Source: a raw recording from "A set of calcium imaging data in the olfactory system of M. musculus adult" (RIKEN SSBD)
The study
Two-photon GCaMP imaging in living adult mice, of sensory neurons, their axon terminals in olfactory bulb glomeruli, and mitral/tufted cells. It compares activity during nasal airflow and during odors at several dilutions.

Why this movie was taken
It is one trial of a concentration series (octylamine and 'Pna', several dilutions, plus a no-odor blank), collected to compare odors and dilutions. Here the odor is 'Pna' (probably phenethylamine) at 1:8100, read from the file label. The mouse is tracheotomized, with artificial sniffing at one cycle per 0.6 s (inferred). GCaMP3 reports calcium in mitral/tufted cells, probably their dendrites in glomeruli. Both panels show the same 509 x 24 µm strip. Top: fluorescence in gray. Bottom: dF/F against the mean of 48-53 s; black no change, red +30%, yellow +80%, white +150% or more, blue -25%, cyan -50%. There are 207 frames, 0.106 s apart, each the mean of 3 scans, covering 48.0-69.8 s of a 73 s recording. Stimulus times are not recorded; onset near 55 s is inferred from other trials, and offset is unknown. Motion and bleaching are not corrected.

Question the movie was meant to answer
Does calcium in the strip change around the time of this dilute odor, and if so where, when and in which direction?

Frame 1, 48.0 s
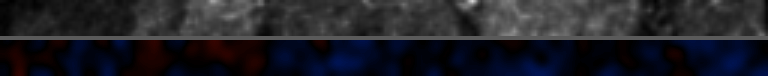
Mitral and tufted cells, the output neurons of the olfactory bulb, are in their pre-odor state here, with GCaMP3 calcium close to its resting level. Each sends a primary dendrite into a single glomerulus, where axons of sensory neurons sharing one odorant receptor release glutamate onto it. Periglomerular and short-axon cells provide inhibition, so an odor can raise calcium in some glomeruli and lower it in others. The strip crosses several labelled patches 50-100 µm or so wide, separated by dim gaps. The patches are probably glomerular dendritic tufts, and the gaps cell-body borders or blood vessels.

The resting bulb is not silent: in other work, airflow alone drives sensory neurons, and mitral/tufted cells follow the sniff. The trial asks whether a very dilute odor, probably an amine, adds to or subtracts from that ongoing activity.

At this moment calcium is slightly above the baseline mean in the bright patch near the dimmest end, and slightly below it in much of the middle and the far end. These weak, opposite deviations could reflect sniff-phase or spontaneous activity, but shot noise or slight tissue motion could produce them too. One frame cannot separate these, and none can yet be an odor response if onset is near 55 s.

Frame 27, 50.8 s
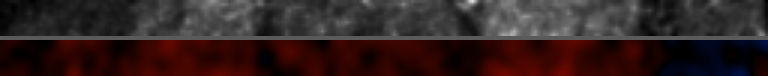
Mitral and tufted cells are still in their pre-odor state, and their calcium rises and falls rhythmically around rest instead of drifting. Between 48.0 and 50.8 s most patches repeat the same small wave about every 0.6 s, reaching roughly 5-10% above the mean at moments such as 48.4, 49.6 and now, and as far below it in between. The dimmest end joins in, so it is probably a faintly labelled glomerulus and not bare tissue. The far-end patch moves less, by 2-5%, and roughly opposite to the others.

A rhythm this regular, at the inferred airflow period, rules out shot noise and favors input driven by nasal airflow. In other work, sensory axons and mitral/tufted cells lock to the sniff even without odor, and the cell types differ in preferred phase (PMC7378796), partly through inhibition. That could explain the opposed patch. A no-odor trial from the same mouse shows the same 0.6 s wave with the same opposed far end. Breathing-linked motion is less likely, because the in-plane tissue position does not follow the wave. Any odor response must exceed this swing.

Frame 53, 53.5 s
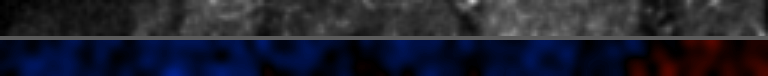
Mitral and tufted cells keep following the airflow rhythm around rest, with no lasting gain or loss of calcium before the presumed odor onset near 55 s. Calcium peaks about every 0.6 s, at 51.4, 52.0, 52.6 and 53.2 s, and falls in between, for example at 51.7, 52.3 and now. The strongest highs, in the large and first patches, reach about 10%. The far-end patch stays mostly opposed and is slightly high now while the others are low; its peak comes about 0.4 s after theirs, or 0.2 s before.

The one-cycle spacing makes sniff-locked input the best explanation. Probably each airflow pulse excites sensory axons, which drive the tufts, and calcium then drops as drive stops and inhibition acts. The opposed patch may receive later input, or a pause in tonic firing at each pulse.

A single low frame like this one is a trough of the rhythm and cannot be read as odor suppression. Suppression would have to remove the highs as well.

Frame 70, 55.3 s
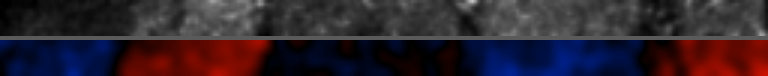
Mitral and tufted cells in two separate glomeruli have probably begun to respond to the odor. Until about 55.1 s the tufts keep their weak airflow rhythm around rest. By 55.3 s calcium is up about 10-15% across the bright patch beside the dimmest end and about 15% across the far-end patch, while the middle stays near its mean and the large patch between them is slightly low.

This frame falls three inferred airflow cycles after 53.5 s, so the sniff phase should match. The first patch was low then and is now clearly high, and the far-end patch exceeds its usual opposed rise of a few percent. The rises stop at glomerular borders and the dimmest end falls, so tissue motion or a general brightening is unlikely.

Probably sensory axons carrying receptors sensitive to this odor now release more glutamate onto these two tufts. The large patch and the dimmest end are both near the bottom of their pre-odor range, as expected at this phase, so neither shows inhibition yet. Persistence over further sniffs is the test.

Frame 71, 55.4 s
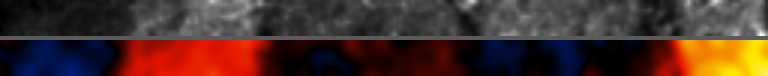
Mitral and tufted cells of the far-end glomerulus are now strongly excited. Within one frame, about 0.1 s, their calcium climbs from roughly 15% to 55-80% above baseline, many times the pre-odor swing. The tuft brightens in place and keeps its texture, so tissue motion is now an unlikely cause. The patch beside the dimmest end rises more modestly, to about 25-30%. The middle stays within its earlier range, and the large patch drifts back toward its mean, so inhibition is still not shown.

A rise this fast and glomerulus-wide probably reflects a synchronous sensory volley: glutamate depolarizes many tufts together, and calcium enters through NMDA receptors and through voltage-gated channels opened by spikes. The unequal gains suggest that the two glomeruli's receptors differ in sensitivity. If the odor is phenethylamine, the far-end glomerulus could belong to a trace amine receptor; in other work this amine activates particular dorsal glomeruli attributed to such receptors (PMC9352350). It is not specific to this odor, however, because octylamine at the same dilution excites it about as strongly in this mouse. Its opposed resting rhythm evidently does not prevent strong excitation.

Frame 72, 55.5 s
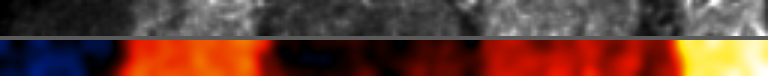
Mitral and tufted cells of a third glomerulus, the large patch between the middle and the far end, have now joined the response. Their calcium goes from about the mean or slightly below to roughly 25-30% above it in one frame, across nearly the whole tuft, so the earlier low was a lag rather than suppression. The far-end tuft climbs on to about 80-150%, and the patch beside the dimmest end to about 40-50%, while the middle stays near rest and the dimmest end slightly low.

The large patch starts about 0.2 s after the other two, within one inferred airflow cycle. Probably its sensory axons have less sensitive receptors and fire later as odor builds up in the nose, or local inhibition delays its tufts. This moment is also near its usual sniff-locked high, which may contribute, though the rise exceeds the pre-odor swing. Whether it outlasts this sniff will separate odor drive from airflow drive.

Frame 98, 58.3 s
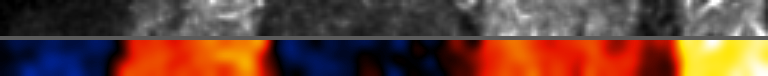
Mitral and tufted cells of three glomeruli stay excited across about five inferred airflow cycles, which makes odor drive far more likely than one airflow pulse, while the cells at the dimmest end are suppressed. All three excited tufts peak within about a second, at 56.1-56.3 s: roughly 70-80% in the first and large tufts and 150% or more, the display limit, at the far end. The large tuft starts late but builds just as high. Calcium then falls cycle by cycle under an airflow ripple, and 58.3 s is a low point of that ripple, at about 45%, 40% and 105% in strip order. Receptor adaptation or presynaptic inhibition of sensory axons could cause the decline.

The dimmest end sits 6-9% below baseline throughout, an underestimate because detector offset dilutes its weak signal. Its airflow peaks no longer reach baseline, unlike before the odor. A no-odor trial lacks this sustained drop, 'Pna' at 1:100 repeats it, and octylamine excites the same area, so this is probably a glomerulus losing tonic activity. Lateral inhibition is one candidate. In other work such suppression usually comes with reduced glutamate input (PMC8059884).

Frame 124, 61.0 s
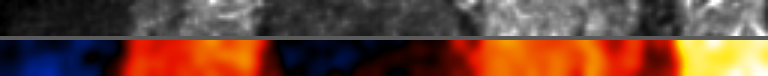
Mitral and tufted cells in all three excited glomeruli are re-driven by odor on every airflow cycle, while the dimmest end stays suppressed. Between 58.3 and 61.0 s calcium peaks each 0.6 s, at about 58.6, 59.2, 59.8, 60.4 and 61.0 s, and falls between. The far-end and large tufts swing by 20-35% of baseline per cycle and the first tuft by 10-15%. These swings in the large and far-end tufts clearly exceed the pre-odor ones, which argues that odor still reaches the nose on each pulse.

The far-end tuft now peaks with the others, having been mostly opposed at rest; strong odor input probably overrides whatever delayed or inhibited it.

The peaks shrink steadily. From 59.2 to 61.0 s they fall from about 42-55% to 32-46% in the first tuft, 59% to 52% in the large one and 127% to 112% at the far end, consistent with slow adaptation or presynaptic inhibition.

The dimmest end remains 5-9% below baseline with its airflow ripple flattened. The half of the middle nearer the first tuft loses its highs too, though this is weaker.

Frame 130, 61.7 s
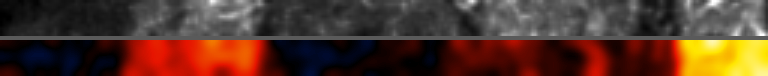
Mitral and tufted cells of the large patch have lost most of their excitation and the suppressed dimmest end has been released, while the other two glomeruli are still re-driven. After the shared high at 61.0 s, the tuft beside the dimmest end bottoms at about 20-35% and regains 30-45% by 61.6 s, and the far-end tuft dips to about 65% and returns to about 90%. That rebound comes one inferred airflow cycle after the last high. The large patch misses it, falling from about 50% to 10%, below its earlier troughs. Only a narrow band of it, perhaps separate dendrites, holds near 20%.

The steep fall suggests its excitatory input nearly stopped, since GCaMP3 itself takes a few tenths of a second to decay. Probably odor in the nose is waning and has dropped below the threshold of this late-recruited glomerulus first; stronger presynaptic inhibition there could look the same.

The dimmest end climbs from about 9% below baseline at 61.2 s to nearly rest at 61.6 s, its first return since the odor response began. Its recovery together with fading drive supports suppression tied to the odor.

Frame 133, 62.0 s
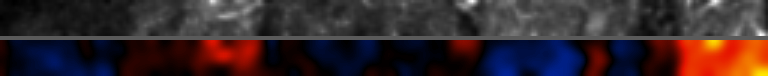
Mitral and tufted cells of all three glomeruli are now losing calcium together, probably because sensory drive is ending. From 61.7 to 62.0 s the far-end tuft sinks steadily from about 85% to 40%, and the patch beside the dimmest end from about 25-40% to 5-15%, both well below their earlier odor-period troughs. At matched phase near 60.2 s they held about 100% and 30-45%, so a sniff low alone cannot explain this. The smooth fall over 0.3 s fits GCaMP3 decaying with little new input; odor leaving the nose is likelier than slow adaptation, and other odor trials from this mouse also change abruptly near this time.

The large patch drops slightly below baseline, by about 10%. That could be post-excitatory inhibition, but it lies within the pre-odor swing. Its narrow band stays near 10-20%, supporting separate dendrites. The first patch also splits: its half toward the middle keeps more calcium, perhaps reflecting different cells or a second glomerulus. The next sniff high, near 62.2 s, will test whether drive has stopped.

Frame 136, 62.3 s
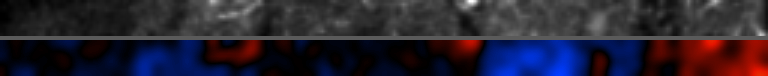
Mitral and tufted cells of the three odor-excited glomeruli get no visible re-drive at the expected sniff high near 62.2 s, so odor-driven input has probably ended or become very weak. Airflow itself continues, because the middle still rises to about 5% above its mean at 62.1 s. The far-end tuft keeps falling smoothly, from about 40% to 15%, roughly halving every 0.2-0.3 s, much as GCaMP3 would decay with little new calcium entry. One small spot retains more, perhaps a dendrite that started higher.

The large patch goes the other way from rest, deepening from about 10% to 17% below baseline. It falls while the middle rises and the dimmest end recovers, so bleaching or general dimming is unlikely. This exceeds the pre-odor troughs of about 10% and suggests real suppression. Periglomerular or granule-cell inhibition, or the cells' own afterhyperpolarization, could outlast the odor and silence airflow-driven firing.

The first patch's outer half also dips about 10% below baseline. The half toward the middle returns to rest on average, with only a few strands still above it, supporting dendrites with different drive. Recovery on later sniffs will show how long suppression lasts.

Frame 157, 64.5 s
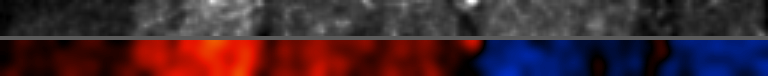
Mitral and tufted cells are now in an after-odor state that differs by glomerulus: two are held below rest, while the first patch is excited again. The far-end tuft finishes its decay by about 62.7 s and settles roughly 10% below baseline. The large patch bottoms about 20% below at 62.5 s and is still 11-18% low, with its airflow swing cut to about half, which favors reduced drive or lasting suppression over a sniff low.

The first patch climbs in steps, one per airflow cycle: its half toward the middle peaks near 16% at 63.4 s, 27% at 64.0 s and over 30% now, with the outer half lagging. The middle peaks near 15% with larger swings. Returning odor is unlikely, since the most responsive far-end tuft stays low. Airflow input is probably acting on tufts released from inhibition or rebounding, in a tissue with almost no in-plane drift. In a no-odor trial this patch also rose briefly after 62 s, to under 20%, so part of the change may not need odor. Octylamine at the same dilution leaves a similar late rise.

Both halves of the first patch rise together, weakening my two-glomeruli suggestion.

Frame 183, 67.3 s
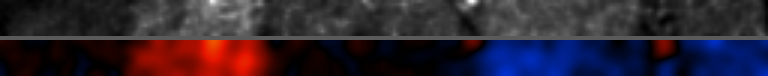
Mitral and tufted cells remain in the split after-odor state: the first glomerulus stays above rest and follows each airflow pulse, while the large and far-end ones stay mostly below it. The first tuft peaks every 0.6 s, at about 30-40% at 65.2 s and 35-47% at 66.4 and 67.0 s, and falls to about 5-25% in the troughs between. Its swing is nearly twice the pre-odor one.

Its low points stay above baseline, probably because airflow input now acts on more excitable tufts. The middle behaves likewise more weakly, swinging from about rest to 10-15%. The large tuft keeps about half its earlier swing, 10-15% below baseline; it eases almost to rest at 66.4 s and then returns to about 14% low, as if airflow reaches it through reduced drive or persisting inhibition. The far-end tuft barely swings, near 8-10% low.

The dimmest end has regained its airflow rhythm and now sits slightly above rest, the reverse of its suppression during the odor. Displacement within the image plane is negligible, so lateral motion does not explain these swings; a small focus shift could still add to the offsets.

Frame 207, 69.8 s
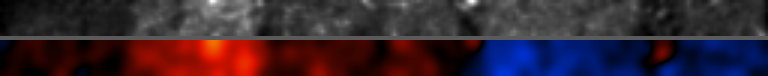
Mitral and tufted cells end the movie in the same split after-odor state, without returning to their pre-odor balance. The first tuft is still paced by the airflow cycle: calcium peaks at about 30-45% every 0.6 s, at 68.1, 68.8 and 69.4 s, and falls to about 10-25% between. The middle swings with it, between rest and about 10%. The large tuft stays roughly 10-17% low, easing at each high, so airflow probably still drives it beneath the offset. The far-end tuft remains 6-9% low. The dimmest end is now up to 12% above rest, perhaps a rebound from its suppression.

The offsets go in opposite directions, so bleaching alone cannot produce them, and in-plane drift is negligible. Lasting changes in drive or inhibition are plausible. Still, in a no-odor trial the large patch wandered from about 13% above rest to 9% below over the same period, so its late low is not clearly beyond spontaneous drift.

The firm answer is excitation of three glomeruli from about 55.3 s, strongest at the far end and fading by about 62.3 s, with suppression of a fourth, at the dimmest end, over the same odor period.

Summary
Mitral and tufted cells relay odor information from olfactory bulb glomeruli, where sensory axons sharing one receptor excite their dendritic tufts and local interneurons inhibit them. GCaMP3 reports the resulting calcium.

From 48.0 to 55.0 s, patches that are probably glomerular tufts rose and fell by about 5-10% every 0.6 s, the inferred airflow period; a no-odor trial shows the same rhythm, so airflow input is the likely source. At 55.3 s calcium rose in the first tuft, beside the dimmest end, and in the far-end tuft; the large tuft between the middle and far end followed at 55.5 s. All three peaked near 56.2 s, at roughly 70-80% in the first and large tufts and 150% or more at the far end, then declined slowly, re-driven on each airflow cycle, to 61.0 s. Over the same period the dimmest end stayed 5-9% below baseline and lost most of its rhythm, recovering by 61.6 s. The large tuft lost its excitation by 61.7 s, and the others decayed steeply by 62.3 s. Afterwards the first tuft climbed above baseline again with enlarged swings, while the large and far-end tufts sat mostly below it until 69.8 s.

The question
Largely answered. Calcium rises clearly in three glomerulus-like patches: two by 55.3 s and the large one by 55.5 s, all still high at 61.0 s. The far-end patch responds most, and the middle shows no strong sustained response. Calcium falls at the dimmest end from about 55.3 to 61.5 s. That drop is small as displayed, because detector offset dilutes a weak signal, but it covers the area, flattens its airflow swing, ends with the odor response and recurs with the same odor at 1:100. Octylamine excites this area, which marks it as a glomerulus. The no-odor trial shows neither the strong excitation nor the sustained drop, only slower swings of up to about 25%, so odor drive is well supported, although stimulus times are inferred and each condition checked is one trial. Late decreases in the large and far-end patches are visible, but spontaneous drift or a focus shift could explain them.

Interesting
1. The dimmest end was suppressed while its neighbor was excited. Lateral inhibition could do this, but in other work suppressed mitral/tufted calcium nearly always came with reduced glutamate input (PMC8059884), which points to less sensory release. The drop is fairly sure, the cause is open. Glutamate and calcium imaging in the same tuft, with GABA receptor block, would separate these.

2. The large tuft joined about 0.2 s late and lost its excitation first. A less sensitive receptor alone fits poorly, because at 1:100 the same tuft is excited only briefly and then falls below baseline. Stronger inhibition at higher concentration, or receptor block, could add to it. Repeated trials across dilutions with sensory-axon imaging and a recorded odor trace would test this.

3. The first tuft kept large rhythmic swings after the odor, reaching about 47%, while the large and far-end tufts stayed low. Octylamine at 1:8100 leaves a similar late rise; the no-odor trial shows only a brief one. Odor may leave glomerulus-specific changes in excitability or inhibition. The swings are sure, the mechanism is a guess. Airflow-off trials, more blanks and local GABA receptor block would test it.

4. The far-end tuft opposed the others at rest but swung with them during odor. The same rest phase appears in the no-odor trial, so a real difference in sniff timing is likely, which strong input overrides. Phase analysis against recorded airflow would test it.

